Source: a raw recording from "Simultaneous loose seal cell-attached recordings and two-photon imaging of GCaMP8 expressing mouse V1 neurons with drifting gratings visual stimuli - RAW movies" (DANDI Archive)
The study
Layer 2/3 neurons of mouse primary visual cortex express a jGCaMP8 calcium sensor from an AAV (synapsin promoter). Lightly anaesthetized mice view full-field drifting gratings with the opposite eye while a loose-seal pipette records one neuron's action potentials. The study asks how quickly and reliably fluorescence reports action potentials.

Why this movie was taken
It is one of many recordings made to test sensors, not chosen for its content. Mouse 478349 (male, Bl/6), about 98 µm deep, jGCaMP8f (brighter as calcium rises) in cell bodies and neuropil. Top: fluorescence, fixed contrast. Bottom: dF/F of the same field against each pixel's 25th percentile, -9.5% (black) to +60.6% (white). The recorded putative pyramidal neuron is about 38% from left, 53% from top of each panel. Pixels 0.42 µm; 0-32.8 s, 198 frames, each averaging 20 raw frames taken at 120 Hz (about 0.17 s), so faster changes are blurred. Smoothed, scan lines realigned; no motion or bleaching correction. Gratings (1 Hz): 180° 1.8-3.8 s, 315° 5.9-7.9, 225° 9.9-11.9, 225° 14.0-16.0, 135° 18.1-20.1, 270° 22.1-24.1, 45° 26.2-28.2, 270° 30.3-32.3. Pipette-recorded spikes: one each at 3.8, 13.5, 18.9 s.

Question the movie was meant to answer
Does fluorescence in the recorded neuron, other cells or neuropil change, and how does any change relate in time to the recorded spikes or gratings?

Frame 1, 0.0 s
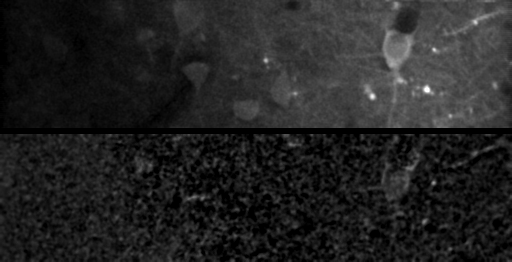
Layer 2/3 of the visual cortex is being watched at rest, before the first grating at 1.8 s and the first recorded spike at 3.8 s. Pyramidal cells and interneurons here receive thalamic and local cortical input. In general, a spike opens voltage-gated calcium channels, calcium enters the soma and dendrites, and jGCaMP8f brightens as it binds calcium, then dims as pumps and exchangers clear it. The neuropil, a mesh of fine axons and dendrites, pools the activity of many cells. The gratings test which of these elements respond, and the pipette gives the true spike times for one cell.

That recorded neuron is the dim, wedge-shaped soma beside a dark diagonal band, probably the pipette's shadow. Its interior is near baseline in dF/F; only its upper edge is raised, which fits a slight tissue shift better than calcium entry. A much brighter neuron has a sensor-rich cytoplasmic rim and slender processes; its brightness could mean more sensor or higher resting calcium. Its soma and a separate neurite, probably a dendrite, sit modestly above baseline, perhaps from spontaneous activity, although their sharp edges could also reflect movement. Other somata and most neuropil are quiet, with no coordinated activity.

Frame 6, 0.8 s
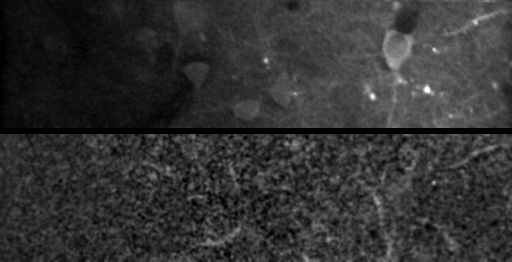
Neuropil calcium has probably risen a little across much of the field, a full second before the first grating, so this looks like spontaneous network activity rather than a visual response. The diffuse dF/F between the cell bodies starts lifting at about 0.5 s and is higher at 0.8 s. In lightly anaesthetized cortex, local populations often drift between quieter and more active states, and many weakly active axons and dendrites would sum to a haze like this.

The thin processes that appear are less secure as calcium events. One runs beside and below the bright neuron, and another curves near a lower soma, but that soma also changes from flat-topped to rounder while a neighbouring cell fades, so the tissue has probably moved in depth, perhaps with breathing. The bright neuron's soma stands out most at 0.3 s and less at 0.8 s, with edges that also suggest movement. The recorded neuron's interior shows no clear rise, consistent with its silence on the pipette.

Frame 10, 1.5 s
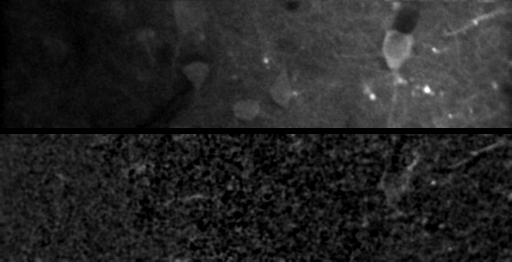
Neuropil calcium has probably drained back toward baseline before the first grating. The haze between the cell bodies thins from about 1.0 s and is clearly lower through the middle of the field at 1.5 s. A rise and fall lasting about a second fits a brief spontaneous bout, with pumps and exchangers clearing calcium as input wanes, though a shift in depth could add to it.

The bright neuron shows no convincing spike-like transient. Its rim and a sideways process stand out at 1.0-1.2 s, fade at 1.3 s and partly return, while the process below it seen at 0.8 s is lost. Alternating edges like these point to tissue moving through the focal plane. A dim soma at the far left brightens diffusely at 1.3 s and has largely faded by 1.5 s; jGCaMP8f is fast enough for a real transient, but one frame cannot exclude movement. The recorded neuron's interior stays at baseline, with only its upper edge raised, matching its electrical silence.

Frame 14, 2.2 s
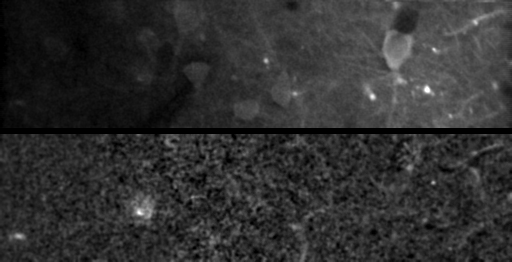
A small set of elements has become active just after the 180° grating began at 1.8 s. The clearest is a soma-sized patch a few cell widths from the recorded neuron, faint at 2.0 s and strongly raised at 2.2 s, with a bright spot inside a softer halo. It is probably a dim or slightly out-of-focus neuron that spiked, with calcium entering faster than it is cleared. A small spot at the far left, perhaps a neurite, brightens from 2.0 s.

Neuropil calcium also climbs from about 1.8 s, mostly through the middle of the field. A delay of a few tenths of a second or less suits visual drive, but the similar rise before any stimulus means spontaneous activity remains possible.

Thin processes that appear at 2.2 s are less certain: the bright neuron's rim loses definition while nearby fibres sharpen, so the focal plane has probably shifted. The recorded neuron's interior shows no clear rise, matching its electrical silence; the grating has not yet made it fire.

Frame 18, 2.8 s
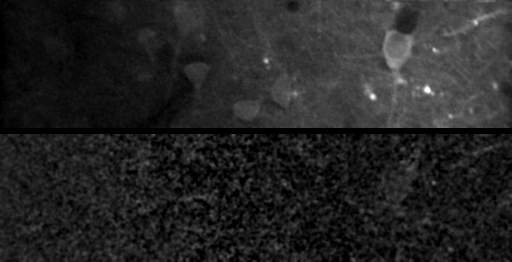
The soma-sized patch near the recorded neuron is losing its calcium signal within a few tenths of a second. Its dF/F drops steeply between 2.2 and 2.3 s, leaves only a trace at 2.5 s and is gone by 2.7 s. Such a quick fall suits jGCaMP8f after a spike or short burst, as pumps and exchangers clear calcium and the sensor releases it. The cell itself stays in place, so movement is a weaker explanation. The far-left spot fades alongside it.

Neuropil calcium also sinks, reaching a low level by 2.7-2.8 s although the grating continues until 3.8 s. The earlier rise was therefore either a brief onset response or another spontaneous bout; one trial cannot separate them.

Fine processes that sharpen at 2.5 s, including one below the bright neuron, mostly fade by 2.8 s and probably reflect focal shift. That neuron's soma is only faintly raised. The recorded neuron's interior remains at baseline, again matching its silence.

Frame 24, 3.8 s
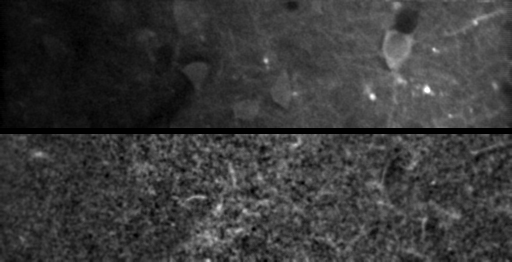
Neuropil calcium has probably risen abruptly across much of the field at 3.8 s, most strongly just below and beside the recorded neuron, after near-baseline levels at 3.5-3.7 s. The diffuse signal gains about 10% in one frame, the steepest rise so far. This coincides with the end of the grating and the recorded spike, so it could reflect an offset response or a spontaneous active bout that recruited this cell. The lower soma loses its outline chiefly because the neuropil around it reaches about 13% above baseline while the soma reaches only 5%; the bright neuron does not dim, so a change of focus explains little of the rise.

The recorded neuron's interior also rises, by about 9%, but the neuropil around it rises by about 14%. Neuropil light spreading into the soma could account for that, so no response to the spike can be separated here.

Before this, a few elements flickered while most somata held their shape. The far-left spot that was active at 2.2 s flashes again at 3.0 s, a dim far-left soma rises at 3.2 s and is gone by 3.5 s, and short neurite segments light for about one frame at 3.2-3.3 s. These are plausibly brief dendritic or axonal calcium events, though fibres crossing the focal plane could look similar.

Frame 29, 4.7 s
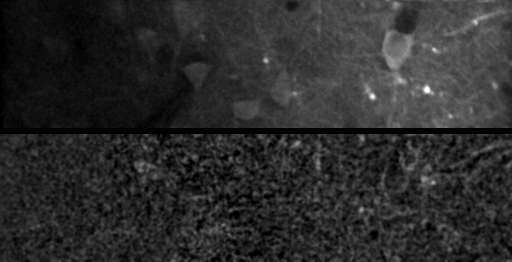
A dim neuron up and to the far side of the recorded cell has probably fired just after the grating ended. Its soma brightens strongly at 4.0 s in raw fluorescence as well as dF/F, while keeping its place. Most of the signal is gone by 4.2 s and a weak remnant lasts to 4.7 s, suggesting fast calcium clearance with a small slower tail. A smaller spot beside the lower soma lights only at 4.0 s; it could be a neurite or a focal shift.

The recorded neuron's interior stays near baseline at 4.0-4.2 s, so its single spike at 3.8 s leaves no visible transient here. Frame averaging, low brightness and noise could hide a small jGCaMP8f response; this does not show that calcium failed to enter. Its upper edge fades by 4.7 s.

Neuropil calcium has fallen since 3.8 s, lingering longest below this cell, so the network bout was brief. The bright neuron's changing outline still suggests movement.

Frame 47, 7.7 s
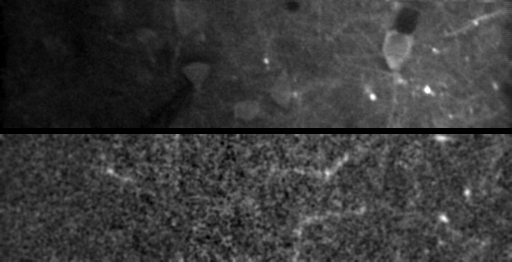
The dim neuron that probably fired just after the first grating has fired again, this time in the gap between gratings. Its soma brightens in place by about 74% at 5.0 s, in raw fluorescence, while the surrounding neuropil is quiet. It halves by 5.2 s and leaves a weak tail of 8-14% at 5.5-6.0 s, so this looks like spontaneous spiking followed by fast clearance. Just before it, at 4.8 s, a small body beside the bright neuron brightens and is quiet again at 5.0 s, probably a dendrite or an out-of-focus cell.

The 315° grating, on from 5.9 s, evokes no strong sustained response in the visible somata. A short neurite segment is bright at 6.2 s and gone by 6.7 s, possibly a local dendritic or axonal calcium event.

Neuropil calcium has probably risen again by 7.7 s, late in the grating, to about 10%. Branched fibres and spots light up with it. The two somata below the recorded cell lose contrast, but they do not dim; the neuropil around them brightens as much or more, so active neurites are at least as likely as a focal shift.

The recorded neuron's interior stays near the level of its surroundings, matching its silence.

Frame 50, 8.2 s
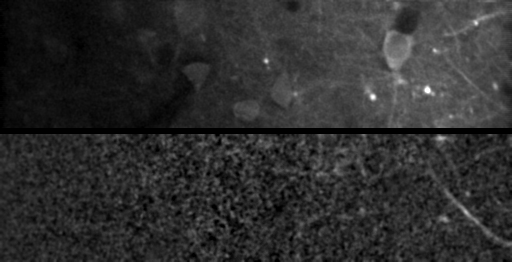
Neuropil calcium has probably subsided as the 315° grating ended at 7.9 s. The diffuse dF/F peaks near 12% at 7.8 s, is still raised at 8.0 s, then falls to about 2% by 8.2 s. This could be loss of visual drive followed by clearance, but earlier bouts ended without a stimulus change.

Two neurites beyond the bright neuron light up in turn. A short curved one shows at 7.8-8.0 s and fades. A second, long and oblique, begins faintly at 8.0 s, stands out along its length at 8.2 s and is gone a frame later. They follow different paths, so this is not one slow signal creeping along a single fibre. Each is probably a dendrite or axon with its own brief calcium event, since a spike would fill such a process within one frame. Nearby bright landmarks keep their shape as the fibres come and go, which makes a focal shift less likely without excluding it. The two lower somata regain contrast as the neuropil around them dims.

The recorded neuron shows no somatic transient, matching its silence through this grating.

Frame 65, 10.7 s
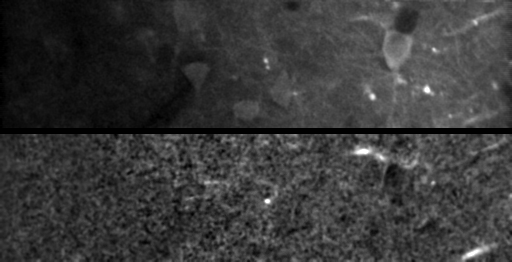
During the 225° grating, on from 9.9 s, no soma responds clearly by 10.7 s, but several fine processes probably take up calcium. A branched tree around and beyond the bright neuron lights together at 10.2-10.3 s and largely vanishes by 10.7 s. A thick process, probably a dendrite, at the bright neuron's upper side rises by about 60% at 10.7 s, together with a fibre near the field's lower edge. The bright neuron itself dims only a few percent and fixed puncta hold, so a focal shift large enough to reveal these processes should have changed more; calcium entry is favoured.

A punctum beside an older one, between the recorded and bright neurons, flashes to about 90% at 9.8 s, before the grating, and then flickers between about 30% and 70% from frame to frame. That suits a bouton or short neurite segment firing repeatedly better than a structure that slid into view.

Before the grating, at 9.0 s, a dim soma just above the recorded neuron and its descending process rise together by about 10% and fade by 9.3 s, perhaps a small spontaneous transient. Neuropil rises a little at 9.8 s, before onset, and to about 8% at 10.5 s, during the grating. The recorded neuron shows no transient, matching its silence.

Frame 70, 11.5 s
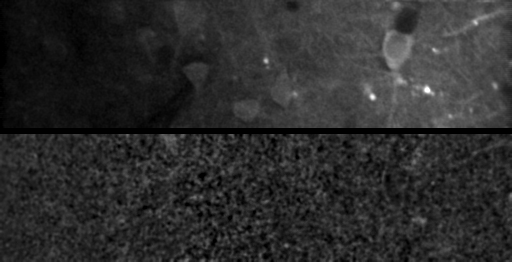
Neuropil calcium has probably fallen to baseline by 11.5 s although the 225° grating runs until 11.9 s. The diffuse dF/F holds at about 5-7% from 10.5 to 11.3 s, then drops below baseline within one frame, so any visual drive of the neuropil was not sustained to the end of the stimulus. No soma shows a clear transient.

The process at the bright neuron's upper side falls from about 43% at 10.8 s to 12% at 11.2 s, and the fibre near the field's lower edge and the flickering punctum fade with it. The bright neuron's own contrast barely changes meanwhile, so clearance of calcium from these fine processes fits better than the tissue moving back in depth.

At 11.2 s a thick branched neurite beyond the bright neuron and a short segment beside a bright spot light strongly, in raw fluorescence too, then weaken at 11.3 s and nearly vanish by 11.5 s. Fast dendritic or axonal calcium entry and clearance would do this; a brief passage through focus is possible but less likely, because neighbouring landmarks hold.

The recorded neuron stays near baseline, matching its silence.

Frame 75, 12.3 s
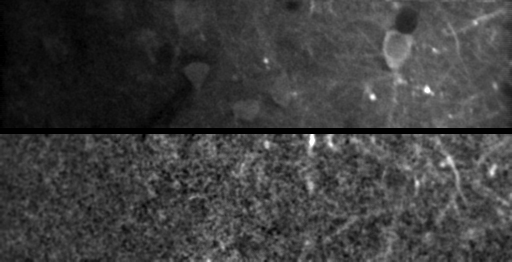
A thin neurite network beside the recorded neuron probably had a brief calcium event just as the 225° grating ended at 11.9 s. At 12.0 s, branched segments and two puncta brighten sharply, and they are almost gone by 12.2 s. One punctum is the site that flickered from 9.8 to 10.8 s, and a short segment seen with it then lights again now, so this is probably one axon with boutons, or a fine dendrite, that fires repeatedly. Its earlier flashes came before and during the grating, so one trial cannot establish an offset response.

Neuropil calcium has probably begun another rise, slightly at 12.2 s and to about 8% at 12.3 s, after the stimulus. The two lower somata lose contrast because the neuropil around them brightens more than they do. A curved neurite beyond the bright neuron shows at 11.7 s, weakens, then returns strongly; it follows the same course as at 7.8-8.0 s, so repeated activity is the likelier reading, though drift through focus could add to it. The bright neuron's rim rises at 12.3 s only as much as its surroundings, so no spike is needed there.

The recorded neuron's interior stays near the level of its surroundings, matching its silence.

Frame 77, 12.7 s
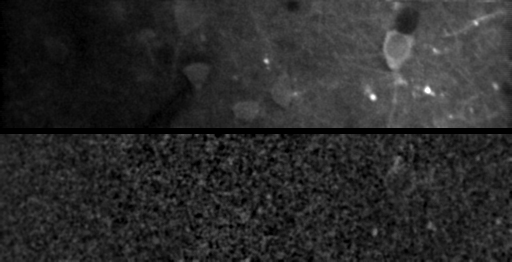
Neuropil calcium has probably drained away again, ending the rise that followed the 225° grating. The diffuse dF/F falls from about 8% at 12.3 s to 4% at 12.5 s and below baseline by 12.7 s. With no grating on, waning network activity and fast calcium clearance would suffice. The two lower somata regain contrast as the haze clears, as expected when the neuropil around them dims; they did not dim during the haze, so they give little sign of a focal shift.

The curved neurite beyond the bright neuron fades by 12.5 s, and unrelated fibres elsewhere fade with it, so several processes were probably active in the same network bout. A few puncta beside the bright neuron remain at 12.5 s and fade by 12.7 s, so brief bouton activity is possible. The bright neuron keeps only a faint streak along its upper edge, more like slight displacement than spiking.

The recorded neuron's interior stays at baseline, as expected before its 13.5 s spike.

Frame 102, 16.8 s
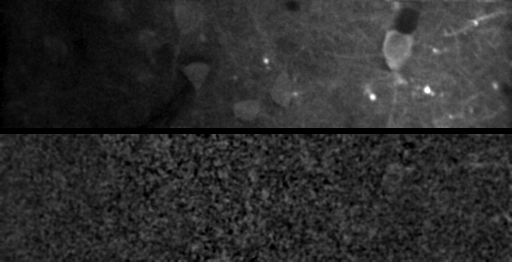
A small body beside the bright neuron probably fired just before the second 225° grating, which began at 14.0 s. It is near baseline at 13.5 s, rises about 50% at 13.7 s and 65% at 13.8 s, is falling at 14.0 s and is gone by about 14.5 s. A thin process leads away from it at 13.8 s, so it is probably a dendrite or an out-of-focus soma, active at the same place at 4.8 s. Because it rose before the stimulus, the grating did not cause it.

The spot beside the lower soma rises by about a quarter at 14.0 s, then by about 74% at 14.8 s, and is mostly cleared by 15.3 s. Two thin fibres light with it at 14.8 s, which suggests a dendritic branch firing during the grating, although one trial cannot show visual drive. Neurites at the field's upper edge and beyond the bright neuron flash at 15.7-15.8 s.

Neuropil rises only modestly, to about 5% at 15.0 s and 3% at 15.5-16.0 s, less than in the first 225° trial, so that response is not reliable.

The recorded neuron's soma is raised by 2-3% beyond its surroundings at 13.7-13.8 s, just after its 13.5 s spike. That is in the expected direction but within the range of the noise.

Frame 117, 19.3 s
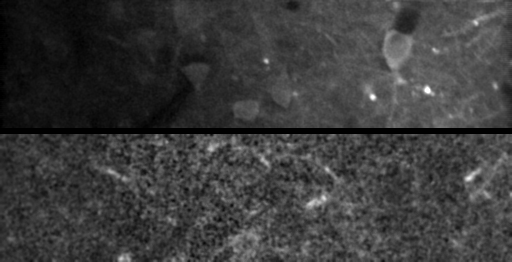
The recorded neuron probably shows a small calcium response to its own spike at 18.9 s. Its edge brightens around much of the outline at 18.8 s, the frame that spans the spike, and the whole soma is raised at 19.0 s, about 6% beyond what the surrounding neuropil predicts. The excess is back in the noise by 19.3 s. Neuropil beside the cell does not rise at 19.0 s and the soma keeps its shape, so haze and movement are weaker explanations. A small signal is expected: jGCaMP8f decays by half in about 40 ms after one spike in cerebellar axon boutons (PMC12045362), so averaging over 0.17 s would dilute it.

Some neurites are probably active too. A thick branched neurite beyond the bright neuron lights at 18.3 s, and a larger branching tree at 18.5 s, each repeating a pattern seen around 10-11 s and gone within a frame or two, while fixed landmarks hold. Both fall in the 135° grating, on from 18.1 s. Neuropil rises to about 5% at 17.6 s and subsides by 18.0 s, before the stimulus, so that rise was not visual.

The lower soma beside the spot jumps by about 14% at 19.0 s and starts to fade. The lower soma nearest the recorded neuron is raised by about 18% at 19.3 s, more at its rim than its centre, which suggests calcium beginning to enter the cell.

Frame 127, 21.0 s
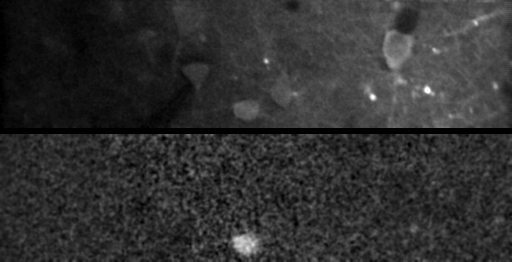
The lower soma nearest the recorded neuron has undergone the movie's clearest calcium transient so far, probably from at least two bursts of spikes. Its raw fluorescence climbs from 18% at 19.3 s to about 50% at 19.8-20.0 s, jumps to about 83% at 20.1 s, dips to 64%, returns to 82% at 20.5 s and falls to 37% by 21.0 s. The cell stays in place and fills its own outline, so focus drift cannot explain this. The climb belongs to the 135° grating, but the two highest peaks come as it ends at 20.1 s and after it. Visual drive fits the start; the later peaks need continued or offset firing, and one trial cannot show tuning.

The rim leads: it outshines the centre from 19.3 to 19.8 s, then the centre catches up and from 20.5 s outlasts it. Calcium probably enters the cytoplasm first and reaches and leaves the nucleus more slowly. Slow decay also fits jGCaMP8f itself, whose decay lengthened about threefold after ten spikes in axon boutons (PMC12045362).

Neuropil stays raised at 6-11% from 19.3 to 20.8 s, its longest bout so far, and is quiet by 21.0 s. A short neurite across the field is repeatedly active from 19.3 to 20.3 s, and the branching tree beyond the bright neuron lights again at 19.5 s. The recorded neuron shows no further transient beyond its neuropil.

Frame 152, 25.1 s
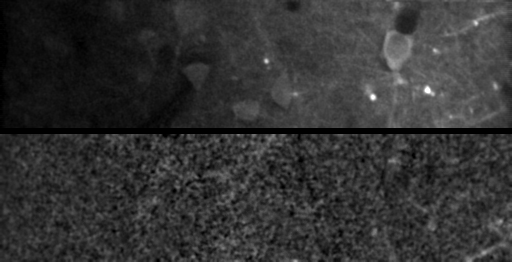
The lower soma nearest the recorded neuron has probably fired again after the 135° grating ended at 20.1 s. Its fluorescence, down to 22% at 21.5 s, jumps to 41% at 21.6 s, brighter at the rim than the centre, with a short process. It drops to about 16% by 22.3 s and is hard to tell from neuropil by 24.5 s. This cell can therefore spike without a grating.

A soma-sized patch on the far side of the recorded neuron, apparently the one active at 2.2 s, brightens by about 38% at 22.3 s, just after the 270° grating began, and falls to 7% by 23.0 s. Weaker rises at 23.3-23.8 s and at 24.3-24.6 s follow, the last after the grating. Onset drive is plausible, but its tuning is untestable here.

The branching tree beyond the bright neuron lights repeatedly from 23.1 to 24.3 s, in the same pattern as at 10.2 and 18.5 s, converging on a bright body at the field's edge. A fixed pattern that returns over many seconds while landmarks hold points to an active dendritic tree rather than focus drift. The spot beside the other lower soma flashes by about 48% at 24.3 s, just after the grating, as neuropil rises to 5-6%.

The recorded neuron is raised about 4% beyond its neuropil at 24.3 s without a spike, which shows how noisy so small a measure is.

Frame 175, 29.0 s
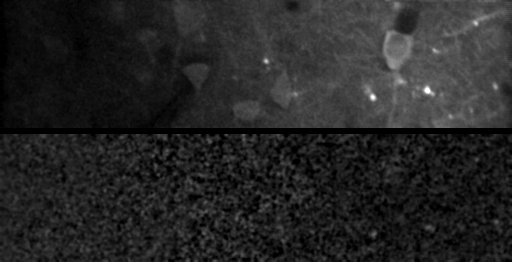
During the 45° grating (26.2-28.2 s), a dendritic tree has probably fired twice, perhaps driven by bursts. The spot beside the lower soma brightens by about 88% at 26.8 s, with two thin fibres, and fades by 27.3 s. At 27.6 s it rises by about 125%, in raw fluorescence, and the same two fibres light strongly; one leads to the spot and a fainter fibre leaves its other side. The spot is therefore probably a branch point or a dendritic trunk crossing the plane. Farther segments point roughly toward it but may belong to other cells. The fixed structures keep their shape, and the same fibres lit at 14.8 s, which favours calcium entry; the tree is quiet by 28.3 s. One trial cannot show tuning.

The adjoining soma rises by about 15% at 27.0-27.1 s, twice its surroundings and just after the spot's first peak, but hardly more than its surroundings at the spot's larger peak. It may have fired on its own, so it is not clearly the tree's parent.

The other branching tree, beyond the bright neuron, lights again at 28.1 s. Neuropil holds at 4-7% through much of the grating, dips at 28.0 s, reaches about 8% at 28.3 s as the grating ends and is below baseline at 29.0 s. The recorded neuron shows no transient beyond its neuropil, matching its silence.

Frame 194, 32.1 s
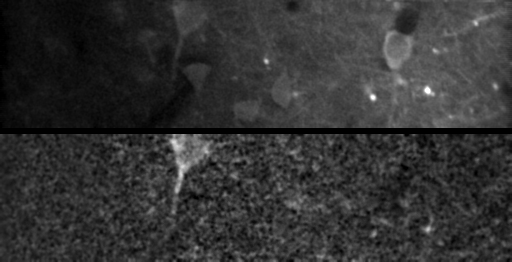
The dim neuron just above the recorded cell has probably fired late in the last 270° grating (30.3-32.3 s). Its soma and process are near baseline at 31.6 s and strongly raised at 32.1 s, by about 21% over the soma, in raw fluorescence, while neighbouring somata hold their outlines. Its edge and process outshine its centre, as expected if calcium enters the cytoplasm before the nucleus and thin processes, with more membrane per volume, change fastest. Its weak rise at 9.0 s, with the same soma and process, was therefore probably a real transient.

The soma-sized patch beyond the recorded neuron, apparently the one active at 2.2 and 22.3 s, brightens at 31.0-31.1 s, by about 43%, and is faint by 31.5 s. Responding in both 270° trials hints at visual drive, but it began within about 0.2 s of the first onset and some 0.7 s after this one, and it also responded near 180° onset, so tuning remains unproven.

The dendritic tree with the spot beside the lower soma fires at 29.8 s, before the grating, with its two fibres again visible, and more weakly at 31.6-31.8 s, during it. It is clearly not tied to one stimulus. Neuropil stays low, at most about 5%. The recorded neuron stays at baseline, matching its silence, despite activity in its immediate neighbour.

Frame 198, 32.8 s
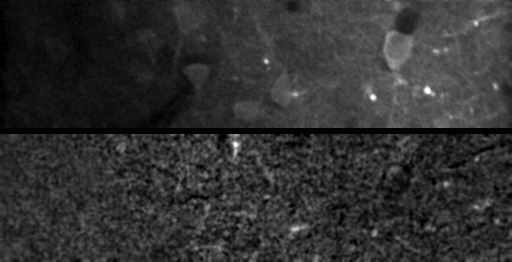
The dim neuron above the recorded cell clears its calcium signal quickly as the last grating ends at 32.3 s. Its soma and process hold only a weak remnant at 32.3 s and are at baseline by 32.5 s. The cell stays in place, so this fits a single spike or short burst followed by rapid extrusion and release of calcium from jGCaMP8f.

At 32.8 s a short neurite segment at the field's upper edge and the spot beside the lower soma brighten, the spot by about 27% in raw fluorescence. The spot's tree has been active several times before, so this is probably another small event, with neuropil rising slightly around it. Puncta that alternate between frames, with paired edges on the bright neuron, look like slight sideways movement.

The recorded neuron ends at baseline. Of its three spikes, only the one at 18.9 s was followed by a rise that stands out from the neuropil; the 13.5 s spike had at most a doubtful one, and at 3.8 s a large neuropil rise hid any response. Other cells and dendrites fired sparsely, both during and between gratings, so visual drive remains plausible but unproven.

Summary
In layer 2/3 of visual cortex, spikes admit calcium, jGCaMP8f brightens, and the signal falls as calcium is cleared. Activity here was sparse, and most somata were quiet most of the time. A soma-sized patch rose at 2.2, 22.3 and 31.1 s. A dim neuron above and to one side of the recorded cell probably fired at 4.0 and 5.0 s, and a small body beside the bright neuron at 13.7-13.8 s. The lower soma nearest the recorded cell gave the largest somatic transient, starting at 19.3 s, with peaks above 80% at 20.1 and 20.5 s and a further rise at 21.6 s. The dim neuron just above the recorded cell fired at 32.1 s. Fine processes were the most active elements: one dendritic tree probably fired at 14.8, 24.3, 26.8, 27.6, 29.8 and 31.8 s, and another, beyond the bright neuron, lit in the same pattern at 10.2, 18.5, 19.5, 23.1-24.3 and 28.1 s. Isolated transients usually cleared within about half a second. Neuropil rose and fell by up to about 11% in bouts of about a second or more, with and without gratings. The tissue drifted sideways by about half a micrometre and jittered, which explains paired edges, but fixed structures mostly kept their shape while fibres and neuropil changed, so movement does not explain most of those events.

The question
Partly. The recorded neuron probably responded to its 18.9 s spike: its soma rose about 6% beyond the surrounding neuropil at 19.0 s, the largest such excess in the recording. One case is not proof; an excess of about 4% occurred at 24.3 s without a spike. The 13.5 s spike was followed by a doubtful 2-3% rise, and a neuropil bout hid any response at 3.8 s. Frame averaging dilutes brief single-spike signals, so a missing response does not mean the sensor failed. Other cells changed clearly, during gratings (lower soma from 19.3 s, dendritic tree at 14.8 and 26.8-27.6 s, dim neuron at 32.1 s) and between them (5.0, 13.7, 21.6 and 29.8 s). Neuropil averaged nearly the same during gratings as between them (2.6% and 2.2%), and differed between the two 225° trials. In other mouse V1 recordings neuropil responds reliably to gratings, and under light anaesthesia its stimulus-independent fluctuations are strongly shared across at least 200 µm (PMC5519560), which fits the bouts here. Visual drive is plausible but unproven.

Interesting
1. The lower soma's rim led its centre as calcium rose (19.3-19.8 s), and the centre outlasted the rim as it fell (from 20.5 s); the dim neuron's edge and process outshone its centre (32.1 s). Calcium may reach and leave the nucleus late, simply by diffusion, or the sensor may be partly excluded from it. In hippocampal neurons the nuclear envelope itself added no measurable delay (PMC1950097). Moderately sure. Fast line scans with a nuclear marker would test this.

2. The spot beside a lower soma flashed at least six times, most often with the same two fibres, during and outside gratings. It is probably a dendritic trunk or branch point. The adjoining soma sometimes rose too (27.0 s) but did not follow the spot, so the parent cell is unknown. Fairly sure it is active; unsure of its origin. Volumetric imaging, tracing the parent cell and recording its spikes would decide.

3. The brightest neuron never showed a convincing transient; even at 12.3 s its rim rose only as much as its surroundings. It may be silent, or heavy sensor expression or high resting calcium may blunt its signal. Low confidence. Targeted recording with evoked spikes, plus a calcium-independent reference dye or lifetime measurement, would separate these.

